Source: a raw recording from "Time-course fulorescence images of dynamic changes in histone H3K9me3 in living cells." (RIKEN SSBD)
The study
The dataset concerns Hismet-HP1aCD, a FRET probe for histone H3 lysine 9 trimethylation, in which full-length histone H3 is linked to the HP1-alpha chromodomain between CFP and YFP. Five short photobleaching (FRAP) recordings compare the mobility in the nucleus of the probe, CFP-H3, a K9 reporter and the probe's W41A chromodomain mutant; two other movies follow the probe and its H3K9R mutant through mitosis.

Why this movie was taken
It is the CFP-H3 recording of the FRAP set. A living COS-7 cell (African green monkey kidney line) expresses CFP-tagged histone H3. Confocal imaging covers a 36 x 9 µm strip across one nucleus. Top panel: CFP fluorescence in grey (440 nm excitation), showing where the tagged protein is, not a FRET ratio. Bottom panel: the same strip in a dye-free channel, inferred to be transmitted light. There are 30 frames, 0.17 s apart, from 0 to 4.96 s. Frames 1-10 precede the bleach; a spot about a quarter of the way from the left edge, near mid-height, is bleached at the start of frame 11 (1.70 s; pulse about 40 ms, inferred). A bright band at the top of that frame is an artefact, inferred to be bleach light. Images are lightly smoothed and enlarged 3x (0.047 µm per pixel), with fixed contrast and no correction for fading. Temperature is unknown. Only about 3.3 s after the bleach is recorded.

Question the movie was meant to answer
How does CFP-H3 fluorescence in the bleached spot and the rest of the nucleus behave after the bleach, and what does this indicate about the protein's mobility over these seconds?

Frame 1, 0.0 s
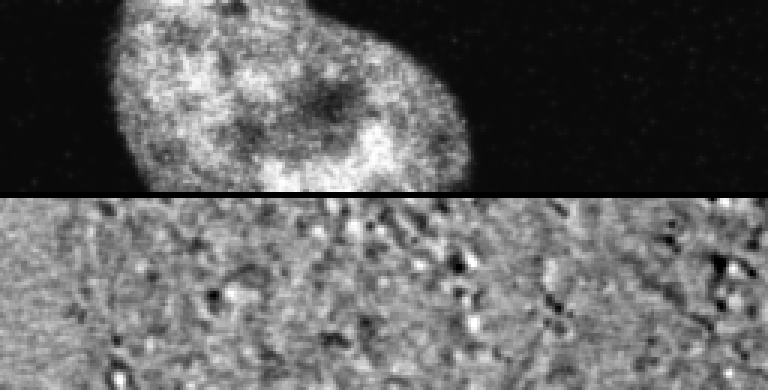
This COS-7 nucleus, an interphase one, has packed CFP-tagged histone H3 into its chromatin. H3 pairs with H4, and two such pairs form the core of each nucleosome, with DNA wrapped around them. Known work on other cultured cells shows that incorporated H3 exchanges over hours, mostly when chromatin is replicated, transcribed or remodelled, whereas unincorporated histone, usually bound to chaperones, diffuses through the nucleoplasm within seconds. The bleach will ask which behaviour dominates here: a bound pool should leave a lasting hole, while a free pool should refill it quickly and draw signal from the rest of the nucleus.

At this moment, before the bleach, CFP-H3 is confined to the nucleus; its signal stops sharply at the nuclear edge, and the surrounding cytoplasm is close to background, so little tagged histone waits outside. Within the nucleus the protein is uneven. It is concentrated in one large, bright mass and smaller patches, probably denser chromatin, and depleted from a central hollow that is probably a nucleolus, though the transmitted-light strip does not confirm it. Such patterning suggests that much of the CFP-H3 is on chromatin, but a single image cannot show how tightly it is held, and some free protein could lie beneath it.

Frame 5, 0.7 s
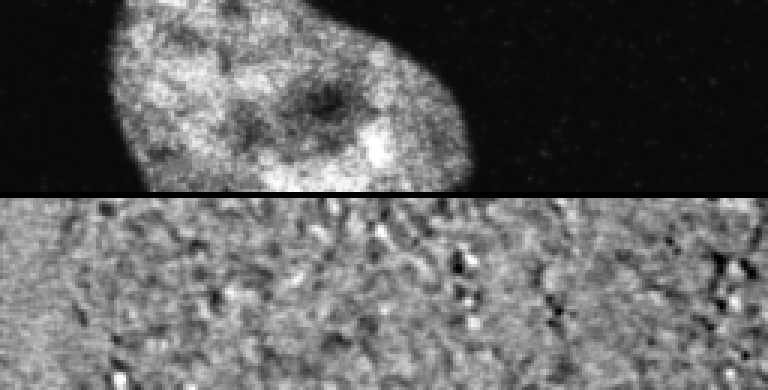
The CFP-H3 landscape holds steady over these 0.7 s. The dense mass, the hollow beside it and the smaller depleted pocket nearby keep their places and outlines, and the nuclear edge does not shift. The fine grain within them changes from frame to frame, but it does so without direction, as expected of photon noise. Chromatin in other living cells jiggles by roughly a tenth of a micrometre in a second, and any such motion here would be hidden in that grain.

This stability fits histone built into chromatin, but it does not prove tight binding: molecules could exchange rapidly between sites while the overall pattern stayed the same. Only marking one patch by bleaching can separate the two. The nucleus shows no obvious overall fading and the cell does not drift, so a hole made in the histone-rich chromatin on the far side of the hollow from the nucleus's tapered end should be readable against a steady background.

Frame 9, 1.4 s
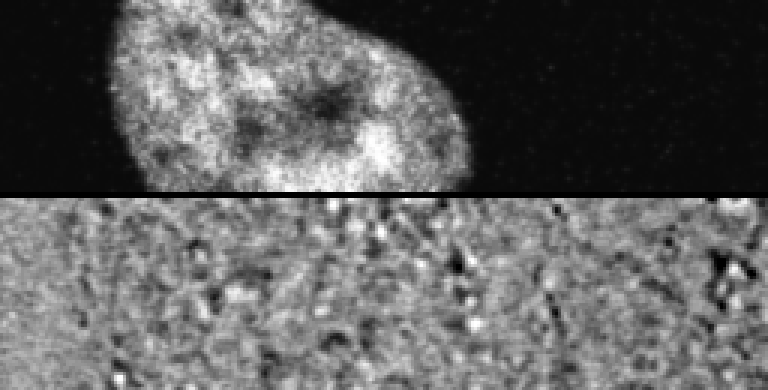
The nucleus shows no net redistribution of CFP-H3 over this interval. The dense mass, the central hollow and the smaller pocket beside it all keep their places. The pocket looks sharper in some frames and blurrier in others, but it neither fills nor grows, and the nuclear edge stays put. The chromatin that carries the tagged histone is therefore stationary at this resolution, with no overall loss of signal large enough to see.

The chromatin about to be bleached, between the hollow and the blunt side of the nucleus, is moderately rich in CFP-H3 and patchy. Its grain flickers from frame to frame, so a small or brief dip there could be lost in noise, while a deep hole lasting several frames could not. The steady pattern still cannot distinguish bound histone from molecules that exchange rapidly among fixed sites.

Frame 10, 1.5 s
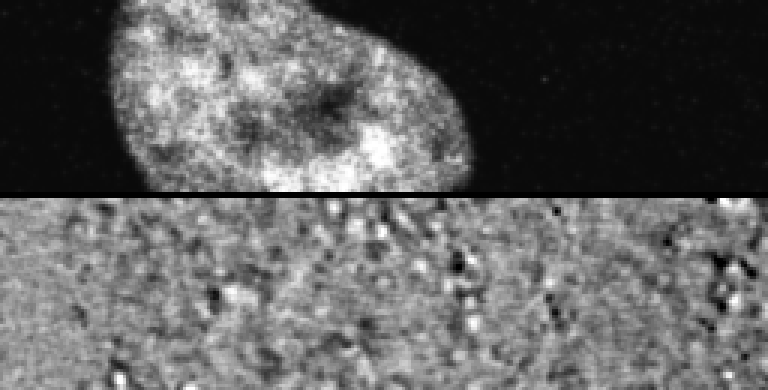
The nucleus reaches the last moment before the bleach with its CFP-H3 pattern unchanged. The dense mass, the hollow and its neighbouring pocket persist, and the nuclear edge has not moved. A small dark gap that looks sharper in the chromatin above the pocket is no larger than the frame-to-frame flicker, so it is not evidence of histone leaving. In transmitted light, a refractile structure overlapping the nucleus also stays put, arguing independently against cell drift.

The patchy chromatin between the hollow and the blunt side still carries clear CFP-H3 signal, giving the bleach something to remove. A pool held in nucleosomes should keep the bleached molecules in place. Freely diffusing histone could spread substantially even during a pulse of about 40 ms, making the first hole shallower and broader, so its initial depth and width will matter as well as any later refilling.

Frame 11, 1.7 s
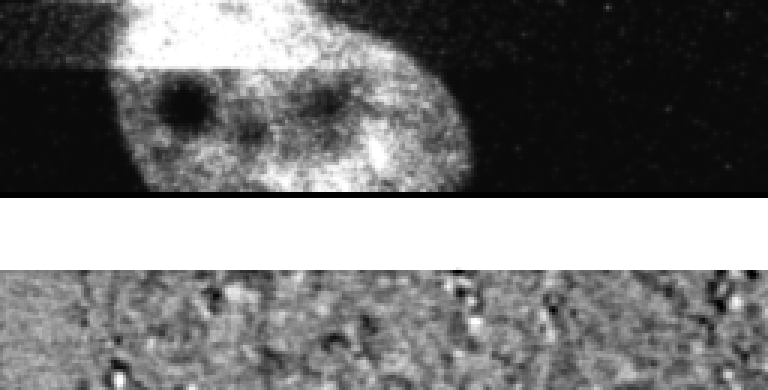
The bleach has destroyed the CFP on nearly all the tagged H3 in a patch between the nucleolus-like hollow and the blunt side of the nucleus. The histone itself is presumably still there but dark. At the centre only about 1% of the earlier signal is left; the loss eases off through a sloping rim, and the patch is about 3.2 µm wide where half the signal is gone. In the same dataset's recording of the K9 reporter, a freely moving probe, the first image after the same kind of pulse still holds about 17% of its signal at the centre, because unbleached molecules have already moved in. The blacker hole here suggests that most CFP-H3 is held on chromatin, but a first image is weak evidence on its own, since even the mobile reporter leaves a deep hole at this moment. Fast refilling by a minor free pool is not excluded.

The chromatin around the hole also dims on the sides that can be read. The blunt side looks darkest partly because its chromatin was poorer in H3 to begin with. The tapered end and dense mass keep their signal. This halo could be stray bleach light, or a small mobile fraction bleached as it passed through the spot; one frame cannot tell which. The pocket and nuclear edge are unmoved, but bleach light hides the upper chromatin.

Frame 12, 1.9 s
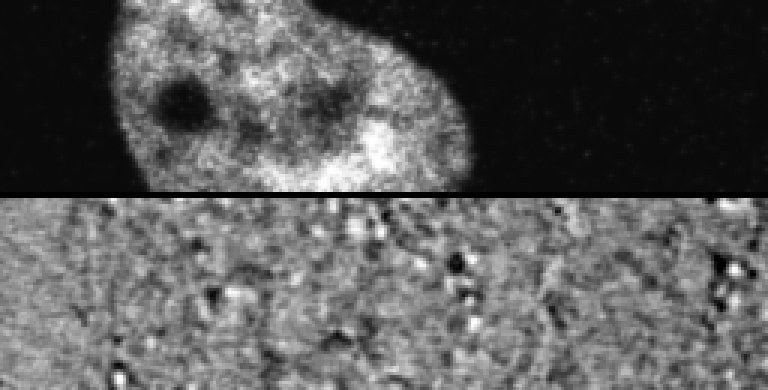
The bleached H3 is staying where it was marked: 0.17 s after the first post-bleach image, the hole has kept its width of about 3.2 µm at half depth and its centre holds only about 2-3% of the pre-bleach signal. This is where bound and free histone part company. In the dataset's K9 reporter recording, freely moving molecules have brought the centre of a similar hole back from about 17% to 57% by the same moment. A free CFP-H3 pool moving like that can therefore be only a few percent of the total, and most CFP-H3 here is probably held in nucleosomes. Slower exchange, over seconds or longer, remains untested.

With the bleach light gone, the chromatin above the hole can be read again and still carries patchy CFP-H3 signal. The loss grades outward on every side: roughly a sixth of the signal is missing from chromatin 2-3.5 µm from the centre and a few percent several micrometres out, while the far tapered end is unchanged. The dense mass, the nucleolus-like hollow and the smaller pocket persist. The chromatin toward the blunt edge has not brightened, so mixing of a mobile fraction gets no support there.

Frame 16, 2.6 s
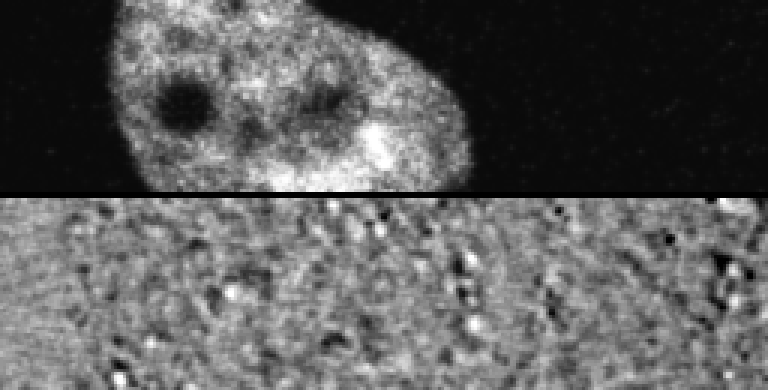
The bleached H3 is still in place about 0.9 s after the pulse, and unbleached H3 has not visibly moved in to replace it. The hole's centre stays at about 2% of its earlier signal, and its width is unchanged. Histone hopping between neighbouring nucleosomes would blur and widen the rim, while rapid unbinding and mixing through the nucleus would lift the whole floor; neither is seen. This weakens the idea of sub-second exchange among fixed sites, which the steady pre-bleach pattern could not rule out, and favours H3 held stably in nucleosomes.

The surrounding chromatin does change a little. Averaged over the region 2-9 µm from the centre, CFP-H3 signal climbs from about 91.5% to 94-95% of its pre-bleach level within 0.2-0.4 s of the last image described, then levels off; the far tapered end stays constant. A few percent of mobile H3 remixing could do this. So could CFP returning from a brief dark state, which in GFP-tagged histone mimics mobility over seconds (PMC4169462). The rise is a single small step, and this movie cannot separate the two. The dimming that remains around the hole fits bound H3 bleached by stray light.

The nucleolus-like hollow remains greyer than the hole, probably because chromatin above and below it contributes light, whereas the bleach beam also darkened out-of-focus chromatin.

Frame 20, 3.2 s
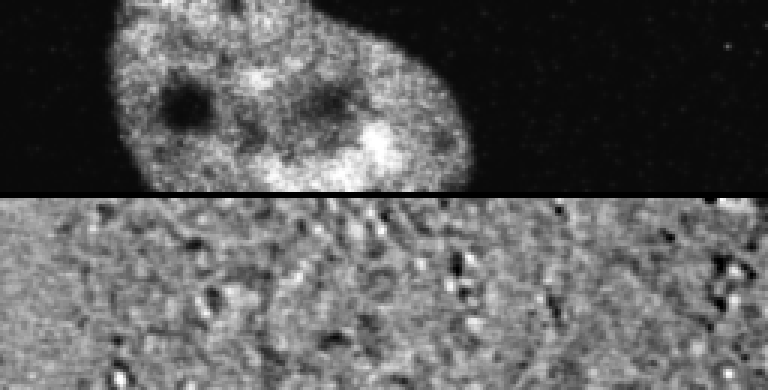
The bleached H3 remains locked in place about 1.5 s after the pulse. The hole's floor stays close to the level outside the nucleus, with no progressive greying from the rim inward or across the whole patch. The hole looks slightly narrower in this latest frame, but the change is about the size of the flicker and does not count as refilling.

The longer wait tightens the limit on exchange. If most H3 left and rebound with a time constant of about 5 s, roughly a quarter of the lost signal should have returned by now, enough to lift the floor visibly. Most CFP-H3 therefore probably stays bound much longer than that, as expected of nucleosomal histone. In other cells, HP1 proteins, which bind chromatin reversibly, recover within seconds.

The dense mass and the rest of the nucleus neither dim nor rearrange visibly, so the unbleached chromatin gives no sign of supplying histone to the hole.

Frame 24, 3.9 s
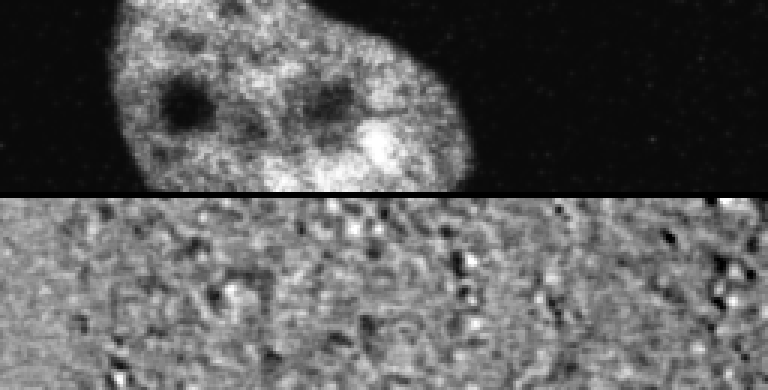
The bleached patch still holds its dark H3 about 2.2 s after the pulse. Its centre remains at 2-3% of the pre-bleach signal, and the slight narrowing seen at 3.2 s did not continue, which confirms it as flicker rather than refilling from the rim. Even with an exchange time constant of 10 s, about a fifth of the lost signal should be back by now. No more than about 2% is, so most CFP-H3 probably stays bound for longer than a minute.

The persistent rim also shows that the chromatin itself is not flowing in: local fibre jiggling, typically a tenth or so of a micrometre over seconds in other cells, could soften the edge but not fill a hole micrometres wide.

The nucleolus-like hollow and a small histone-poor spot above the hole stand out in this frame, but their signal is within its usual flicker, so neither is losing histone.

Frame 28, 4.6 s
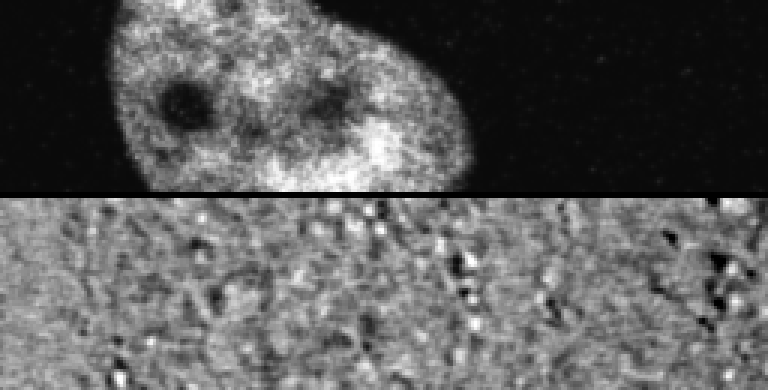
The bleached H3 is still held in its patch about 2.9 s after the pulse, and neighbouring chromatin has supplied almost no replacements. Averaged over the last four images, the centre of the hole sits at about 3.5% of the pre-bleach signal, against about 2% soon after the pulse. So small a rise, near the limit of the noise, could be a trace of exchange or CFP slowly regaining fluorescence. With a 10 s exchange time constant, about a quarter of the lost signal should have returned by now, so the case for stable nucleosomal binding strengthens. The rim keeps its width.

The chromatin around the hole shows no further brightening. It has stayed on a plateau since shortly after the pulse, a few percent below its earlier level overall and lower near the rim. A lasting local dimming fits stray light hitting bound H3 better than mobile molecules bleached in passing, which would have dispersed through the nucleus.

The histone-poor spot above the hole stays within its usual flicker, with no lasting change in its H3 content.

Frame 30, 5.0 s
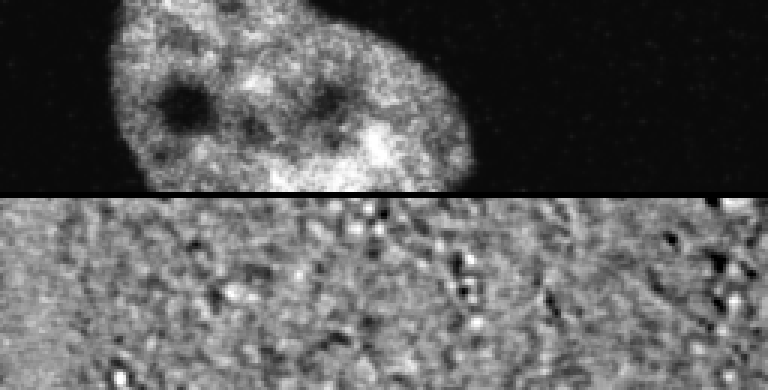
The bleached H3 stays in place to the end of the recording, about 3.3 s after the pulse. The hole is still about 3.2 µm wide at half depth, and its slightly ragged rim is within the flicker. Its centre averages 4-5% of the pre-bleach signal over the last images, only 2-3% above its level just after the pulse. Even with a 10 s exchange time constant, over a quarter of the lost signal should be back. If this small rise is all exchange, the time constant is of the order of two minutes. If part of it is CFP recovering from a dark state, exchange is slower still. So little recovery in the hole also means that hardly any of the CFP there had merely entered a short-lived dark state.

The smaller pocket and the histone-poor spots above the hole and near the blunt edge keep their places and signal, so no histone is visibly leaving them. The dense mass persists without dimming.

CFP-H3 therefore behaves as an essentially immobile, probably nucleosomal, protein over these seconds. A free pool of a few percent, and exchange over minutes to hours, remain beyond what this movie can resolve.

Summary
This COS-7 nucleus holds most of its CFP-tagged H3 as a fixed part of chromatin, probably in nucleosomes, where H3-H4 pairs form the core wrapped by DNA. From 0 to 1.5 s, the histone pattern stayed steady: a dense mass, a nucleolus-like hollow and smaller histone-poor pockets kept their places. That stability alone could not exclude rapid exchange among fixed sites.

At 1.7 s the bleach destroyed the CFP in a patch about 3.2 µm wide at half depth, without necessarily removing the histone. By 1.9 s the centre held only 2-3% of its earlier signal, so free, diffusing H3 can be only a small part of the pool. Through 2.6, 3.9 and 5.0 s the hole neither widened nor moved, and its centre rose only to 4-5%. Chromatin around the hole lost a graded share of signal on every side. Averaged over the region 2-9 µm from the centre, its signal climbed from about 91.5% to 94-95% of its earlier level by about 2.2 s, then stayed level. The far end of the nucleus and the dense mass did not dim.

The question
CFP-H3 in the bleached spot regains only about 2-3% of its signal in about 3.3 s. If all of that is exchange, the time constant is of the order of two minutes; if some is CFP recovering from a dark state, exchange is slower. The dataset's own recordings show what mobility looks like: the K9 reporter refills a similar hole with a time constant of about 0.3 s, and Hismet-HP1aCD recovers from about 3% to 16-18%, mostly within two seconds. Most CFP-H3 is therefore essentially immobile on this timescale, as expected of nucleosomal histone.

The movie answers clearly for seconds: compare 1.5 s with 1.9, 3.9 and 5.0 s. It answers only partly for mobility overall. A free pool of a few percent is possible, exchange over minutes to hours is untested, and each construct is judged here from one cell.

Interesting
First, the chromatin around the hole brightens by about 3% in the first half second, then stops. A small mobile pool remixing, or CFP returning from a brief dark state, could cause it; photoswitching of GFP-tagged histone is known to mimic a fast fraction (PMC4169462). Confidence is moderate in the step, low in its cause. Repeats in fixed cells, or with a dye that does not photoswitch, would separate these.

Second, the nucleolus-like hollow stays greyer than the bleached hole. Chromatin above and below probably contributes light, but histone within the hollow is possible. Confidence is high in the difference, low in its cause. A nucleolar marker with z-stacks, and bleaching inside the hollow, would help separate these.

Third, a halo of dimmer chromatin persists around the hole on all sides. The blunt side looks darkest partly because it was dimmer beforehand. Stray light hitting bound H3 fits better than mobile H3 bleached in passing, which should have dispersed. Confidence is moderate. Radial profiles from bleached fixed cells would show whether the halo forms without histone movement.

